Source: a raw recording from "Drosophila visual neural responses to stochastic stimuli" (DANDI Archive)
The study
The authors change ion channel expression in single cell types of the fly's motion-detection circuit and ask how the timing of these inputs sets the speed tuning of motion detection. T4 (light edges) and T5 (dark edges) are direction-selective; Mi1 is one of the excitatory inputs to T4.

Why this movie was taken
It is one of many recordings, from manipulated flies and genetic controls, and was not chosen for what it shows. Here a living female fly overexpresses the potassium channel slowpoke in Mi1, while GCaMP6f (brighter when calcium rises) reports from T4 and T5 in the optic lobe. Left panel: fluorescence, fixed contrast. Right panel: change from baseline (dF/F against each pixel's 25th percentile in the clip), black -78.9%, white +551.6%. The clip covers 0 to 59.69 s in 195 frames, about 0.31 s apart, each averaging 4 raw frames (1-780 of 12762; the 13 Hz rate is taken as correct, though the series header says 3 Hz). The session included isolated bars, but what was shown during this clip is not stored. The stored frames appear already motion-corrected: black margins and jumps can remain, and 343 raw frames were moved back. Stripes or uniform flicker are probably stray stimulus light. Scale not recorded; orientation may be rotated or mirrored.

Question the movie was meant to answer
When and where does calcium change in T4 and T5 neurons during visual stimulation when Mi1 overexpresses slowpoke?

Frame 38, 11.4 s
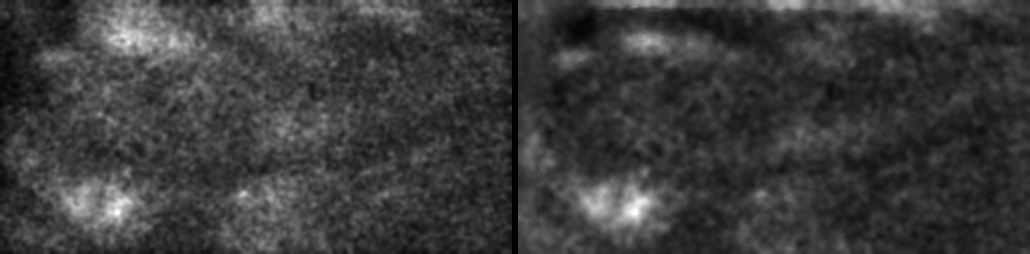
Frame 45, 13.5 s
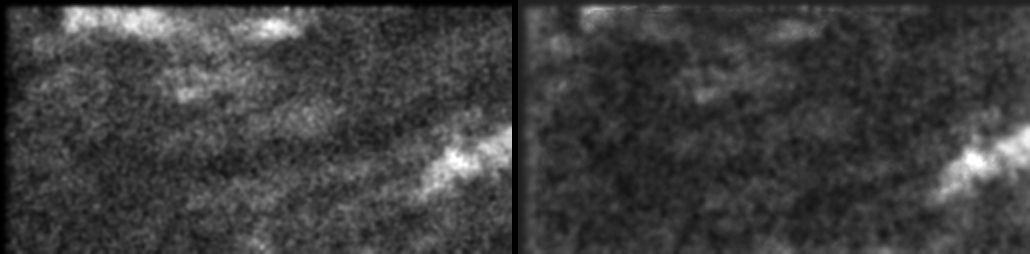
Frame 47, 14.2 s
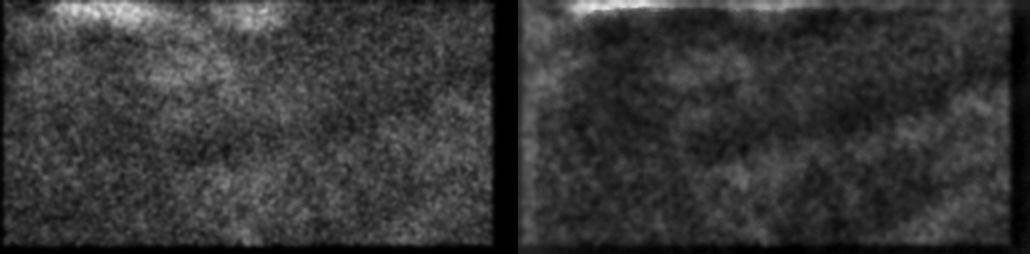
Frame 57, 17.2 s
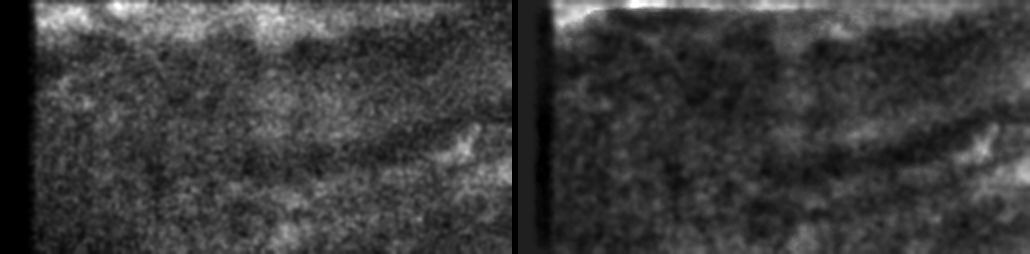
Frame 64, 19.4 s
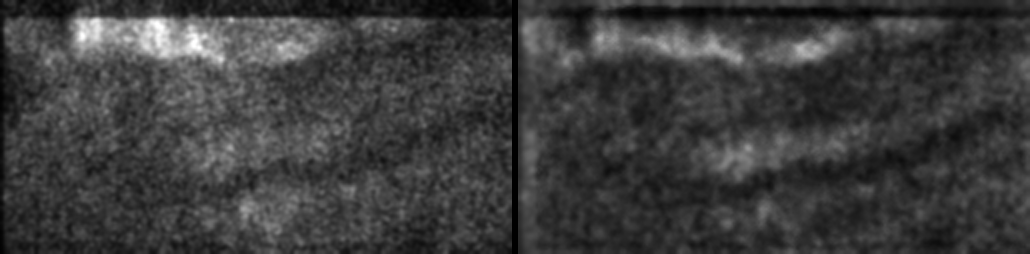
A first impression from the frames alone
Opposite-going calcium waves use two closely apposed sheets of one band. Seen: activity travels near-to-far twice (about 11.4-13.5 and 24.0-25.8 s), deeper in the lower band, and far-to-near twice (about 33.8-35.7 and 46.2-47.7 s), just beneath the dark strip. The narrow strip-hugging line at 33.8 s and the deeper clusters at 25.2 s show the offset best. Known: T4/T5 subtypes with different preferred directions end in separate lobula plate layers. Inference: the band may hold two neighbouring layers with opposite preferences, not separable by resting fluorescence, so wave direction may map a boundary that anatomy here does not show. The principle is known; the layer identity is not, and focal depth could exaggerate the offset.

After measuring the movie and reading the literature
Opposite motion directions light up neighbouring brain layers
In one fly's visual brain, four waves of activity (two each way) ran along two neighbouring thin layers according to their direction, the textbook arrangement of motion-detecting cells, and one control fly clearly showed the same order for one pair of waves.

What cannot be tested comes first: there is no stimulus log, layer marker or z-stack, so stimulus direction and layer identity are inferred. The source paper could not be opened.

T4 and T5 cells send terminals to the lobula plate, where each layer carries one preferred direction. The first reader saw waves running one way along the lower band lie deeper than waves running back. In this fly, 4 of 4 waves fit. In well-registered frames, near-to-far waves A and B peak 25-38 px below the dark strip in 11 of 11 segment-frames, and far-to-near waves C and D peak at 21 px or less in 26 of 28; both exceptions are in D. Relocating the strip in each frame keeps the difference. These values come from only four events, and B is weak: its shallow sheet is also active and its brightest frames register poorly.

The boundary is not wholly hidden at rest. Averaged quiet frames show two bands, at 11-14 and 29-32 px, over the right two thirds of the band, matching the two sheets of activity.

Could processing make this? Averaging four raw frames blurs depth and merges raw frames at different shifts; motion correction misplaced frames 38-41, 81-82 and 109-111. Such errors could blur or shift a sheet, and probably do so in B. They do not readily produce opposite depths in frames aligned to one reference, or two resting bands. The baseline-change panel was not used. The clip covers 780 of 12762 raw frames, so consistency beyond it is unknown.

Five of six flies respond in all four time windows; the sixth in three of four, not above chance. This fits a shared stimulus programme. The depth order repeats clearly in 1 of 5 other movies, a genetic control, for A against C (11 of 11 columns), although D reverses in its left columns. It repeats in part in a second control (82-88% of columns) and is not shown in three. A pixelwise cross-check failed its null in 3 of 6 movies, including this one. The control makes slowpoke unnecessary for the layering, but a second Mi1-slo fly has not shown it.

The best explanation, inferred, is two neighbouring lobula plate layers with opposite preferences, probably 1 and 2; layers 3 and 4 also form an opposing pair. PMC5582866 already describes this map, as do PMC8769539 and PMC5047565. Nothing is new in principle; what is left is a way to assign layers in this unlabelled recording.

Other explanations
1. Axial or lateral motion shifts one sheet. Against: A, C and D differ in frames registered to one reference at r 0.63-0.82, and still differ with the strip relocated in each frame. For: frames 38-41, 81-82 and 109-111 are displaced, and small axial motion cannot be excluded without a z-stack. Probability 0.05 as the main cause.
2. Stray stimulus light or whole-frame brightness. Against: activity is thin, curved with the tissue and textured. Probability <0.01.
3. Deep activity comes from cell-body fibres or somata. For: round spots and fibres in frames 80-83 and at the lower edge. Against: A is a continuous sheet lying on a resting band. Perhaps 0.1-0.2 for part of B and for D's two deep points.
4. Slowpoke in Mi1 causes the layering. Against: same order in one control clearly and one in part. Probability 0.02.
5. Four-frame averaging or motion correction creates the offset: see the full report. Probability 0.02.

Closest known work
Nearest: PMC5582866 (opened). T4/T5 terminals imaged in all four lobula plate layers; layer 1, most frontal, front-to-back; 2 back-to-front; 3 up; 4 down (citing Maisak 2013); its text describes a pixel map with uniform preference per layer and selectivity near 0.8. Same: adjacent layers with opposite preference. Differs: gratings and edges with a known stimulus, not travelling waves in an unlabelled clip. Left as new: nothing in principle; only this recording's assignment.

PMC8769539 (opened): GCaMP6f in T4/T5 terminals; layers A and B front-to-back and back-to-front, retinotopic; its new point is the tuning spread inside layers.

PMC5047565 (opened): four cardinal directions activate specific sublayers of the lobula plate.

PMC6797552 (opened): chiasm anatomy, context only.

Maisak 2013 itself was not found in the collection.

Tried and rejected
First-pass registration was too weak during waves; redone with an iterated reference. A pixelwise cross-check (A/C preference predicting B/D preference) against a shift null gave: main 0.82, below its null 95th percentile of 0.90 (31 shifts only); rec_15982794 0.43 against 0.53, below; rec_15982416 0.37 against 0.47, below; rec_15982614 0.80 against 0.66, rec_15982849 0.58 against 0.45, rec_15982695 0.39 against 0.36, above. It fails in 3 of 6 movies, including the main one, and is not used as support. Automatic whole-image travel slopes disagreed with the expected sign in 2 of 24 cases (rec_15982695 C +0.9; rec_15982416 B -17.2), where static patches and several neuropils share the view. A check was empty; a check stopped with an error and was rerun as a check.

